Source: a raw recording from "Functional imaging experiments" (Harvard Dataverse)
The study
27 tethered flies, each with one mushroom body output neuron type labelled (MBON03, MBON04 or MBON22), were imaged by two-photon microscopy in five 5-min trials. Housing (single or group) and the introduction of a second, freely moving fly differed between flies.

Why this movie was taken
It is epoch 1 of 5, the alone (control) trial, 10 min after mounting, of a head-fixed adult female Drosophila on an air-supported ball. File label "iso-alone" is inferred to mean single-housed and never given a second fly. MBON04 (MBON-beta'2mp-bilateral) neurites express GCaMP6s and tdTomato. Three panels show one field: top, green, GCaMP6s (calcium); middle, GCaMP6s dF/F, black (0 or less) through purple and orange to pale yellow (2 or more), F0 being each pixel's 20th percentile, with dim pixels damped; bottom, magenta, tdTomato, calcium-insensitive structural marker. Single plane, 0.311 µm/pixel, orientation unknown. 300 frames, 1.00 s apart (0 to 300.6 s), each the mean of 8 raw frames, so faster events are blurred. Aligned rigidly on tdTomato and smoothed; exposed edges are filled by reflection. Focal drift, deformation and bleaching are uncorrected; changes shared with tdTomato may not be calcium. The authors excluded the first minute because laser-scanning onset appeared to affect fluorescence. No timed stimulus; walking is not shown.

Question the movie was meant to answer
What is MBON04's calcium activity in a fly that is alone, does it vary over the trial and across the neurites, and is any change absent from tdTomato?

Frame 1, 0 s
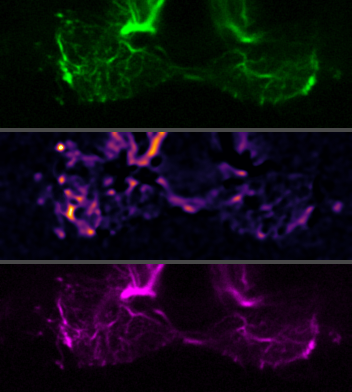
MBON04 is a mushroom body output neuron type, one cell per hemisphere, that sends neurites to both sides. From other work, it is putatively glutamatergic, its sparse dendrites lie in the β'2mp compartment and its dense axons project bilaterally (PMC4273437). Cholinergic Kenyon cells drive it at synapses that local dopamine neurons can change, and other output neurons contact its axon directly (PMC7909955). Its output is thought to bias the fly toward or away from what it senses. Here the fly is alone, so the trial probes ongoing activity. When MBON04 is depolarised, calcium enters its neurites and GCaMP6s brightens, while tdTomato should report only where the membrane lies.

The neurons form two fine, branching arbors, fed by thick neurites and joined by a thin midline bridge; whether these are dendrites or axons cannot be told from this plane. GCaMP6s is already elevated, patchily, over each point's own low level: in part of the thick neurites, along the bridge, and in puncta at the outer edge of one arbor. That may be calcium, but bleaching or a slightly different focal plane could also raise values this early, and the authors distrusted the first minute because of scanning onset. One frame cannot establish whether MBON04 is active.

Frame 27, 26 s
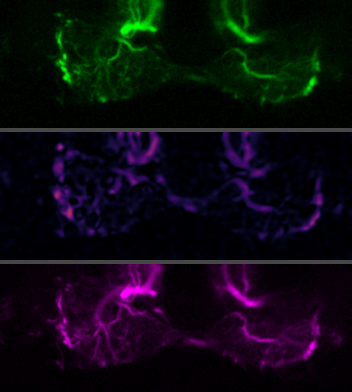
MBON04's calcium probably rises as scanning starts and then falls for about 20 s, in both arbors together. GCaMP6s in the fine branches climbs until about 2 s, then drops by 20 to 23% by 20 s, and by about 27% in the midline bridge, while tdTomato falls only 5 to 9% and its branching stays fixed. A decline shared by both sides in a steady plane fits a response to scanning onset that decays, perhaps light-driven, but faster bleaching of GCaMP6s could add to it. The feeding neurites, although hot in dF/F, change no more than tdTomato does, so their brightness mainly reflects focus.

The brain then most likely shifts in depth between 22 and 26 s, so the new pattern cannot be read as MBON04 falling silent. In tdTomato, a thick curved branch and its daughters come into view within the more densely branched arbor, and the main neurite of the other arbor sharpens. The strongest puncta in dF/F fade in the same step, while weaker elevation appears along the newly sharp neurites. Probably a movement of the fly or its brain carried different stretches of the same neurites into focus.

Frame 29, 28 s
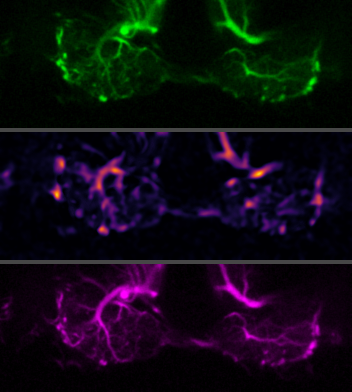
The brain probably keeps shifting in depth, carrying new stretches of MBON04 into focus, so the higher dF/F is not good evidence of firing. In tdTomato, the thick curved branch of the denser arbor sharpens, one long daughter becomes traceable to the arbor's lower margin, and the opposite main neurite narrows and gains a side branch. dF/F rises along these same neurites and fades from the thick neurites feeding the denser arbor. Most of this happens between 26 and 27 s, and the new pattern then holds with a little more strengthening.

A faint rise also spreads through fine branches of both arbors and marginal puncta. A small calcium increase, perhaps from Kenyon cell input or the fly moving, could be hidden there, but many of these branches also change in tdTomato. The curved branch remains relatively weaker in GCaMP6s than in tdTomato; lower calcium, different reporter content or slightly different focus between channels could explain that.

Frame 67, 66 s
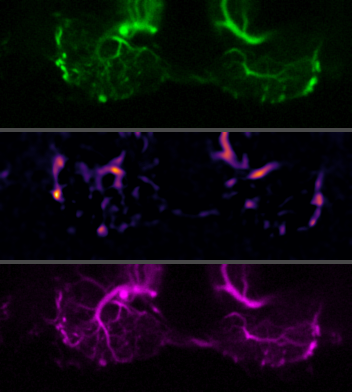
MBON04 probably has at least one clear calcium rise here, then settles at a low level. Between 34 and 36 s GCaMP6s brightens by about 18% in the denser arbor's fine branches and bridge, and by about a third along its curved branch, while tdTomato changes by 3% or less. The other arbor follows more weakly, by about 5%. The rise is gone by 39 to 40 s, too fast for bleaching. A smaller bilateral elevation spans roughly 42 to 46 s, when depth also wobbles.

Calcium then drops within about 3 s: by 48 s fine branches have lost 11 to 14% of their GCaMP6s on both sides, about twice the loss in tdTomato. They stay low to 66 s, even while tdTomato shows the curved branch strongly. This suggests that MBON04's input eased in steps rather than by a smooth decline, although scanning onset may still influence this first minute.

At 53 s, dF/F jumps in the thick neurites and bridge, but tdTomato changes shape with it, so the brain probably moved in depth. The persistent hot patches, including marginal puncta, mainly reflect focus relative to F0 rather than sustained firing.

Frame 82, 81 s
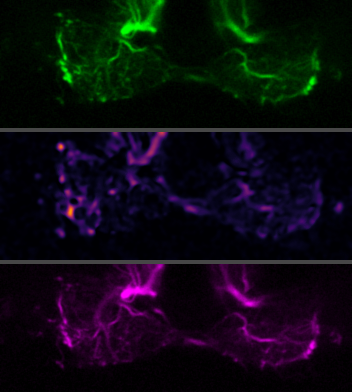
MBON04 probably has a brief calcium rise across both arbors, starting just before the brain shifts in depth. Between 78 and 79 s GCaMP6s climbs 10 to 13% in fine branches on both sides and in the bridge, while tdTomato keeps its pattern and brightens only 2 to 3%. The elevation continues to 81 s, strongest in the less dense arbor. Because it begins before the structure changes, refocusing is not enough to explain it. Input shared by both neurons, or firing of one neuron whose neurites cross the midline, would reach both sides together; fly movement could accompany it.

The strong, patchy part of the dF/F change is mechanical. From 80 to 81 s tdTomato shows the denser arbor's curved branch fading into fainter daughters while the feeding neurites sharpen. dF/F leaves the other arbor's thick neurite and appears in the feeding neurites, bridge and outer-edge puncta. This recalls the pattern at 0 s, so the brain probably moved back toward its earlier depth.

From 66 to 78 s MBON04 shows no lasting change: the hot patches weaken around 71 s and recover, with slight blurring of tdTomato, suggesting small depth wobbles.

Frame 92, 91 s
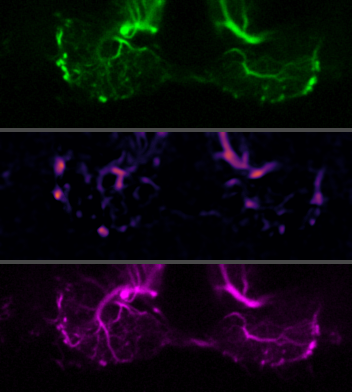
MBON04's bilateral calcium rise probably ends here. It peaks near 82 s, and by 84 s GCaMP6s has already dropped about 10% in fine branches of both arbors and 17% in the bridge, while tdTomato there is unchanged. By 90 s the fine branches are about 15% dimmer than at 83 s on both sides, although tdTomato in them is equal or slightly brighter. Neurites leaving focus would have dimmed both markers, so falling calcium is the better explanation. A small rebound near 86 s is brief, and the arbors are low by 88 to 91 s.

Meanwhile the brain probably moves back in depth, as tdTomato shows the denser arbor's thick curved branch sharpening with its long daughter. The strongest dF/F moves with this shift, leaving the feeding neurites, midline bridge and an outer-edge punctum for the short fork beneath the feeding neurites, the opposite main neurite and other marginal puncta. This pattern forms by 86 s, softens at 88 to 89 s and sharpens again by 91 s, as expected from a wobble in depth rather than branch-by-branch firing.

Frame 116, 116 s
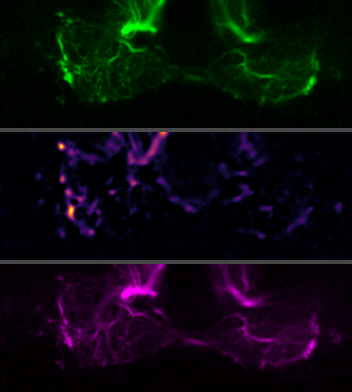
MBON04 probably has a brief calcium rise across both arbors around 100 s. From a low level at 91 to 97 s, GCaMP6s climbs within about 4 s by 30% in the denser arbor's fine branches, 19% in the other's, about 40% in the bridge and 50% along the curved branch. tdTomato wobbles in focus at 99 s but at the 100 to 101 s peak is only 2 to 8% brighter than at 97 s. The feeding neurites do not join in: there both markers change by 4% or less. A change through both arbors and the bridge fits depolarisation of the whole neuron, from Kenyon cells or other inputs, better than single neurites entering focus.

Most of it decays by 103 s, before the main shift, faster than tdTomato dims. From 104 s the brain probably moves in depth: the curved branch and its long daughter fade in tdTomato and the opposite main neurite blurs, while dF/F moves into the feeding neurites and outer-edge puncta. The puncta still brightening at 116 s follow this new focal pattern, so they are weak evidence of local calcium.

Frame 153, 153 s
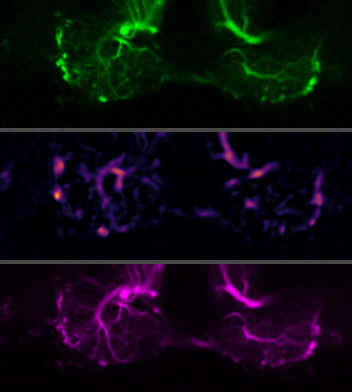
MBON04 shows no clear calcium event between 116 and 147 s. Fine branches of both arbors mostly stay near or below baseline, without a rise like that around 100 s. The feeding neurites, bridge and outer-edge puncta hold much the same dF/F pattern, dipping slightly at 122 s, strengthening from about 129 s and weakening again by 147 s, while the rest of the arbor does not rise with them. The exception is near 136 to 137 s, when fine branches lift faintly on both sides, most visibly in the less dense arbor, and the puncta weaken. tdTomato brightens by a similar 5 to 6% and shifts slightly, so refocusing explains much of this and any calcium rise is very small. Such a pattern fits a fairly steady depth with small wobbles better than repeated firing.

Between 147 and 153 s the brain probably shifts in depth again. tdTomato reveals the denser arbor's thick curved branch and its long daughter, and sharpens the opposite main neurite. dF/F leaves the feeding neurites and appears along these same structures, the short fork and different marginal puncta. Fine branches do not rise above what this depth normally shows, so little calcium change accompanies the movement.

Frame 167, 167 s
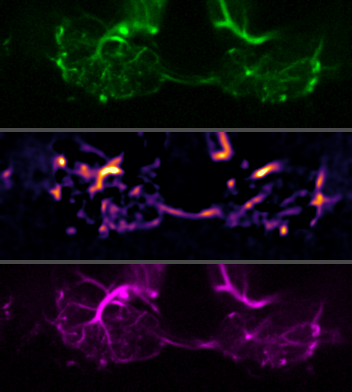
The brain most likely moves further in depth twice, near 158 s and again at 167 s, so these strong dF/F values are weak evidence that MBON04 fired. Each time tdTomato changes with GCaMP6s: the upper curved branch thickens and its side branches appear, the bridge becomes a continuous strand, and the opposite arbor's main branch is replaced by processes radiating from one point. Between these excursions, at 160 to 165 s, the neurites return close to their 155 s arrangement and dF/F weakens. Two nearly identical patterns suggest the same plane was revisited.

Calcium could still add to this. dF/F also rises in fine branches of both arbors and the bridge, and a short arc beneath the curved branch brightens far more in GCaMP6s than in tdTomato. Fly movement could both shift the brain and excite MBON04. However, the arc may simply carry more GCaMP6s relative to tdTomato, and its low F0 when out of focus would inflate dF/F.

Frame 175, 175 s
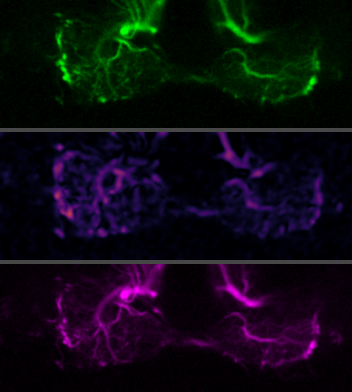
MBON04 probably begins a calcium rise at 173 to 174 s, while the brain moves back toward its earlier depth. Between 171 and 174 s GCaMP6s brightens by about 18% in the denser arbor's fine branches and 14% in the other's between 171 and 174 s, although tdTomato over 172 to 174 s dims. At 174 s, compared with the similar tdTomato pattern at 165 s, GCaMP6s is 19% higher in the denser arbor, 22% in the bridge and 7% in the other arbor, while tdTomato is 3 to 5% lower. Two markers moving in opposite directions cannot come from refocusing alone, so this is good evidence of calcium, strongest in the denser arbor. Fly movement might excite MBON04 and shift the brain together.

The end of the strong, patchy pattern is mechanical. As the curved branch fades in tdTomato between 172 and 175 s, the fork beneath it sharpens, the bridge shrinks to a short segment, and the opposite arbor's radiating processes give way to its main branch. Before that, the hot pattern held from 167 s apart from a dip at 171 s, when tdTomato weakened too and both recovered within a second, as in a depth wobble.

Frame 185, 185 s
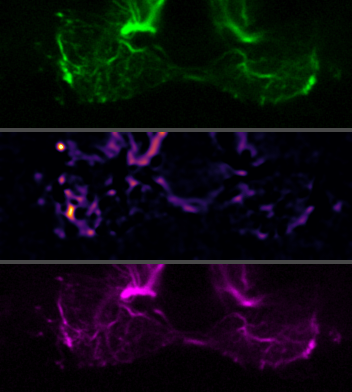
MBON04's calcium rise probably lasts as a plateau to about 178 s. GCaMP6s stays high in the fine branches of both arbors, the bridge and the denser arbor's curved branch, at about 10% above the level expected for this depth, with no separate peak. It is weaker by 180 s and near its expected level by 181 to 182 s. A rise of several seconds on both sides fits depolarisation of the whole neuron, as around 100 s. The fall is less certain than the rise, because tdTomato dims by almost as much between 178 and 180 s, as a change in focus begins.

Between 180 and 182 s the brain most likely shifts in depth. In tdTomato the curved branch breaks into faint daughters and the opposite thick neurite blurs. dF/F concentrates in the feeding neurites, bridge and outer-edge puncta, recalling the 81 and 116 s patterns. The puncta's strengthening to 185 s is therefore weak evidence of local calcium. Fine branches rise slightly again from 183 s, by about 5%, too little to call an event.

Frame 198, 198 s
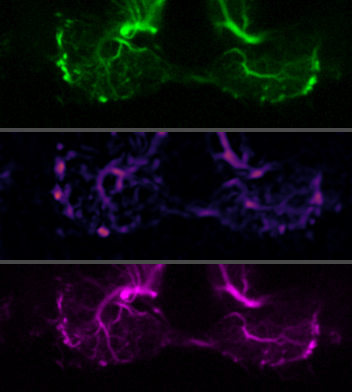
MBON04 probably has a small, slow calcium rise across both arbors, highest at 187 to 190 s. Fine branches on both sides are then 11 to 12% brighter in GCaMP6s, and the bridge 19% brighter, than at 145 s, when tdTomato showed almost the same neurites; tdTomato and the feeding neurites are no brighter. The rise fades between 190 and 195 s while the plane is nearly steady. Its gradual course over several seconds suggests a modest change in drive rather than a sharp burst. The feeding neurites and outer-edge puncta keep nearly the same dF/F, as expected from a steady focal plane.

The brain then most likely shifts in depth, starting slightly by 196 s, when the hottest puncta weaken, and mostly between 196 and 198 s. tdTomato brings back the denser arbor's thick curved branch and long daughter and sharpens the opposite thick neurite. dF/F leaves the feeding neurites for these structures, the short fork and other marginal puncta.

At 198 s dF/F also rises weakly through fine branches, but tdTomato in them brightens by a similar amount, so this is weak evidence of calcium.

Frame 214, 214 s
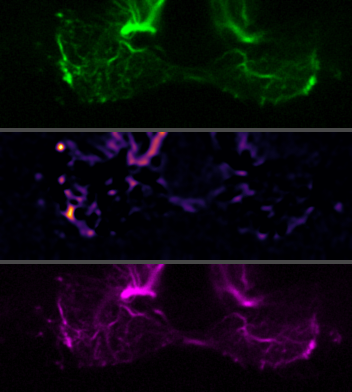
MBON04 probably has a brief calcium rise across both arbors just after a shift in depth. Between 203 and 205 s the brain most likely moves: the denser arbor's curved branch fades in tdTomato and dF/F goes to the feeding neurites, as at 116 and 185 s. Only then, from 205 to 207 s, does GCaMP6s climb by 13% in the denser arbor's fine branches, 6% in the other's and 16% in the bridge, while tdTomato changes by about 1% and its pattern holds. The rise persists to 210 s, weakens at 211 s and is gone by 212 to 214 s, still with steady tdTomato. A rise and fall in one plane is good evidence of calcium, perhaps following excitation linked to fly movement. The outer-edge puncta keep brightening meanwhile, which fits slight focal drift.

The weak elevation seen at 198 s is less certain. GCaMP6s falls 5 to 8% by 201 s while tdTomato in the same fine branches stays level, which modestly favours a small calcium rise, but the curved branch is still sharpening in tdTomato, so settling in depth could contribute.

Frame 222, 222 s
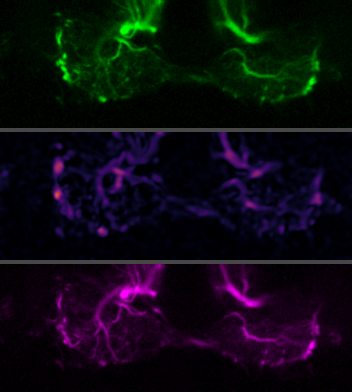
MBON04 probably has another small, bilateral calcium rise, peaking near 221 s, again paired with a shift in brain depth. Until 217 s the feeding neurites and outer-edge puncta hold the same dF/F and fine branches stay near baseline. A faint rise appears in fine branches of both arbors at 218 to 219 s, while the feeding neurites are still hot, so it starts before most of the focal change. However, tdTomato already shows the denser arbor's curved branch becoming slightly clearer, so early refocusing is not excluded.

Between 219 and 221 s the brain most likely shifts: tdTomato brings in the curved branch and long daughter and sharpens the opposite main neurite, and the strongest dF/F moves with them. By 222 s the diffuse rise weakens slightly while the short fork, main neurite and new marginal puncta strengthen, which hints at two overlapping processes. As at 198 s, fly movement could drive both, though motion artefact remains possible; a decay in a steady plane would favour calcium.

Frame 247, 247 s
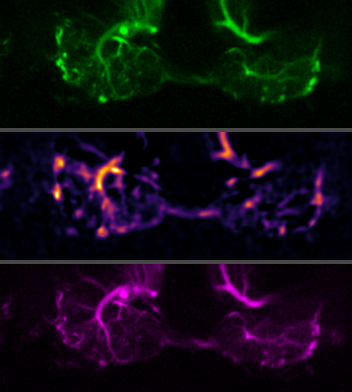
MBON04 probably has two calcium rises here, on top of several depth shifts. At 226 to 227 s GCaMP6s jumps in both arbors. Compared with 225 s, fine branches at 227 s are 16% brighter in the denser arbor and 9% in the other, and the bridge 20% brighter, although tdTomato in them is unchanged. Much of this is gone a second later. From 245 s a larger rise begins: by 247 s GCaMP6s exceeds its 242 s level by 20% and 9% in the two arbors, 19% in the bridge and 36% along the curved branch, while tdTomato, in nearly the same pattern, is only 5 to 9% higher. Depolarisation of the whole neuron fits better than a slight refocusing, and the denser arbor is affected more.

The changes in pattern are mostly mechanical. Around 224 to 226 s, and again by 239 s, tdTomato thickens the curved branch and shows processes radiating from one point in the opposite arbor, as at 167 s, and dF/F becomes strong there. At 230 to 235 s the curved branch fades in tdTomato and this hot pattern disappears, as expected from revisiting one plane.

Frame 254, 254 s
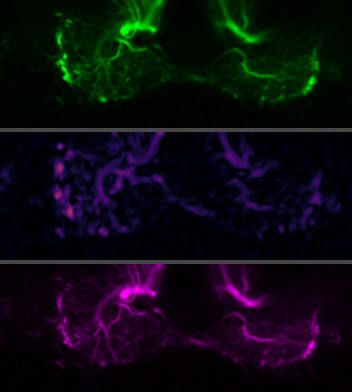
MBON04 probably reaches a strong calcium peak at 247 to 251 s, spread through both arbors. At 249 s GCaMP6s in the fine branches is 15% and 11% brighter on the two sides, the bridge 18% and the curved branch about a third brighter than at 167 s, when tdTomato showed nearly the same plane and was no dimmer. Against 54 s, at a similar depth, the two arbors are about 25% brighter. The brain also moves slightly deeper until 249 s, which thickens the curved branch in tdTomato and exaggerates dF/F where F0 is low, but depth alone did not give this brightness on the earlier visits. Strong input, perhaps accompanying fly movement, could cause it.

From 251 s the brain most likely moves back: the curved branch fades in tdTomato, the fork beneath it sharpens, and the opposite arbor's radiating processes give way to one main branch. dF/F falls with them. Fine branches are still about 10 to 16% above the level expected for their depth at 252 s, and close to it by 254 s, so calcium probably declines over about 3 s while the plane changes. A weak elevation remains in the denser arbor.

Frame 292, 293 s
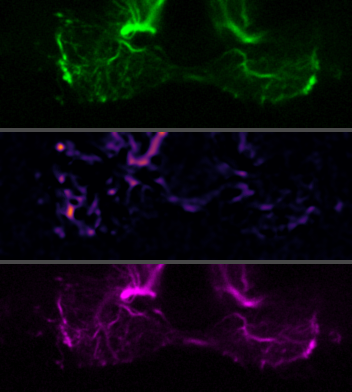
MBON04 is quiet in both arbors from about 256 to 267 s, then probably has a calcium rise across both sides at 269 to 272 s. GCaMP6s at 271 s is about 15% above its 266 s level in fine branches of both arbors and 19% in the bridge, while tdTomato rises only 2 to 4% and keeps the same branching. The rise precedes the refocusing at 273 s, and the feeding neurites do not join it, so it is one of the clearer events. By 273 to 275 s it has weakened. Kenyon cells or other inputs to MBON04 could drive it. The arbors reach another minimum near 290 s and have begun to climb by 293 s.

The strongest dF/F still reports which neurites are in focus. By 260 s it concentrates in the feeding neurites and outer-edge puncta as the denser arbor's curved branch fades in tdTomato. The branch is clearer at 273 and 279 s, when the puncta weaken. It breaks into faint daughters by 287 s, when they are hottest, and partly returns by 293 s as they cool. Puncta that follow tdTomato structure this closely are weak evidence of local firing.

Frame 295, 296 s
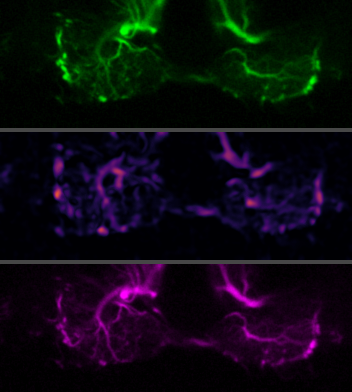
MBON04's calcium probably keeps rising in both arbors before the brain shifts in depth. The climb that began after the minimum near 290 s continues: by 295 s GCaMP6s is 12 to 16% above its 291 s level in fine branches on both sides and in the bridge, with a smaller 2 to 7% rise in tdTomato, while the feeding neurites and outer-edge puncta keep nearly their earlier pattern. A rise that starts before most of the structural change fits depolarisation of the whole neuron, perhaps with a fly movement that also displaces the brain. tdTomato already shows the denser arbor's curved branch slightly clearer at 295 s, so early refocusing may add a little.

Between 295 and 296 s the brain most likely shifts abruptly: tdTomato brings in the thick curved branch and its long daughter and sharpens the opposite thick neurite. The strongest dF/F moves to these structures, the short fork and different marginal puncta. The diffuse rise also strengthens, to about 8% above what this depth usually shows in both arbors and 12% in the bridge. Part of that step is therefore probably calcium, although the jump itself cannot be divided exactly.

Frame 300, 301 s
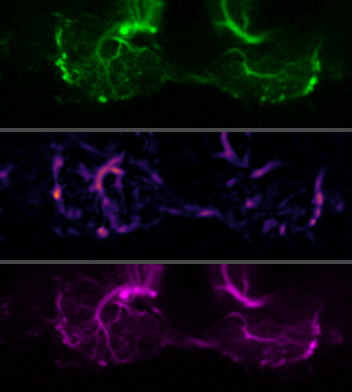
MBON04's calcium rise probably peaks near 298 s and fades mainly in the less dense arbor. At 297 s GCaMP6s in fine branches is about 20% brighter on both sides than at 91 s, when tdTomato showed nearly the same plane and was brighter, so the elevation is unlikely to be focus. By 301 s the less dense arbor has lost about 9% of its GCaMP6s against 5% of its tdTomato and is back near its expected level. The denser arbor and bridge stay 5 to 11% above theirs, so the two sides may not decay equally.

The denser arbor's curved branch jumps in dF/F at 298 s and stays above its 296 s level, while tdTomato thickens there, so further settling in depth probably contributes.

Over the trial, this lone fly's MBON04 fluctuates repeatedly, with rises of roughly 10 to 30% in GCaMP6s lasting a few seconds and shared by both arbors and the bridge. They are clearest near 36, 82, 100, 174 to 178, 207, 227, 249 and 271 s. The brightest patches in dF/F, especially in the feeding neurites, mostly follow tdTomato and do not establish local activity.

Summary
MBON04 carries mushroom body output. From other work, Kenyon cells drive it at synapses that dopamine can reweight, and it sends dense axons to both hemispheres (PMC4273437). In this lone fly, the labelled neurites form two fine arbors joined by a midline bridge. Their calcium probably rose and fell repeatedly, with GCaMP6s changing by roughly 10 to 30% for a few seconds at a time. The clearest rises came near 36, 82, 100, 174 to 178, 207, 227, 249 and 271 s, with slower or smaller ones near 189 and 291 to 298 s. At each, GCaMP6s changed far more than tdTomato between moments when tdTomato showed nearly the same neurites. The arbors were low at 48 to 66, 88 to 97 and 256 to 267 s. An initial rise decayed over 20 s; the same fly's next two trials also start with a rise, which fits an effect of scanning onset.

The brain also moved repeatedly between a few depths (for example at 26, 81, 147 to 153, 167, 203 to 205, 224 to 254 and 296 s), bringing the thick curved branch or the feeding neurites into focus. tdTomato changed with them.

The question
The movie answers this largely. MBON04's calcium varies over the trial, mostly in step across both arbors, the bridge and the curved branch, and these changes are mostly absent from tdTomato. The 249 s peak was strong even against earlier visits to the same depth. By contrast, the feeding neurites follow tdTomato closely and show no such rises, and the brightest patches at 0, 91 and 167 s mostly mark which structures are in focus, exaggerated by a low F0. The absolute calcium level is not measured. Bleaching differs between the markers, so slow trends are uncertain. One fly cannot show what being alone contributes.

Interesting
First, both arbors rise together within the one-second resolution. Shared input could do this, but so could one neuron whose neurites cross the midline. Confidence in the synchrony is high, in either cause low; labelling a single MBON04, or cutting the bridge, would separate them.

Second, some rises are larger in the denser arbor (36, 174, 247 s), while that near 82 s is larger in the other. The two neurons might be driven unequally, or the plane may sample different branches on each side. Confidence is low; volumetric imaging of both arbors would test it.

Third, fly movement might both displace the brain and excite MBON04, since several rises sit beside depth shifts (79, 174, 205, 295 s). Across the trial, however, the size of the shifts does not predict calcium within 6 s either way, and the 271 s rise began in a steady plane. I consider the link weak; behaviour video with a calcium-insensitive green reporter as control would test it.

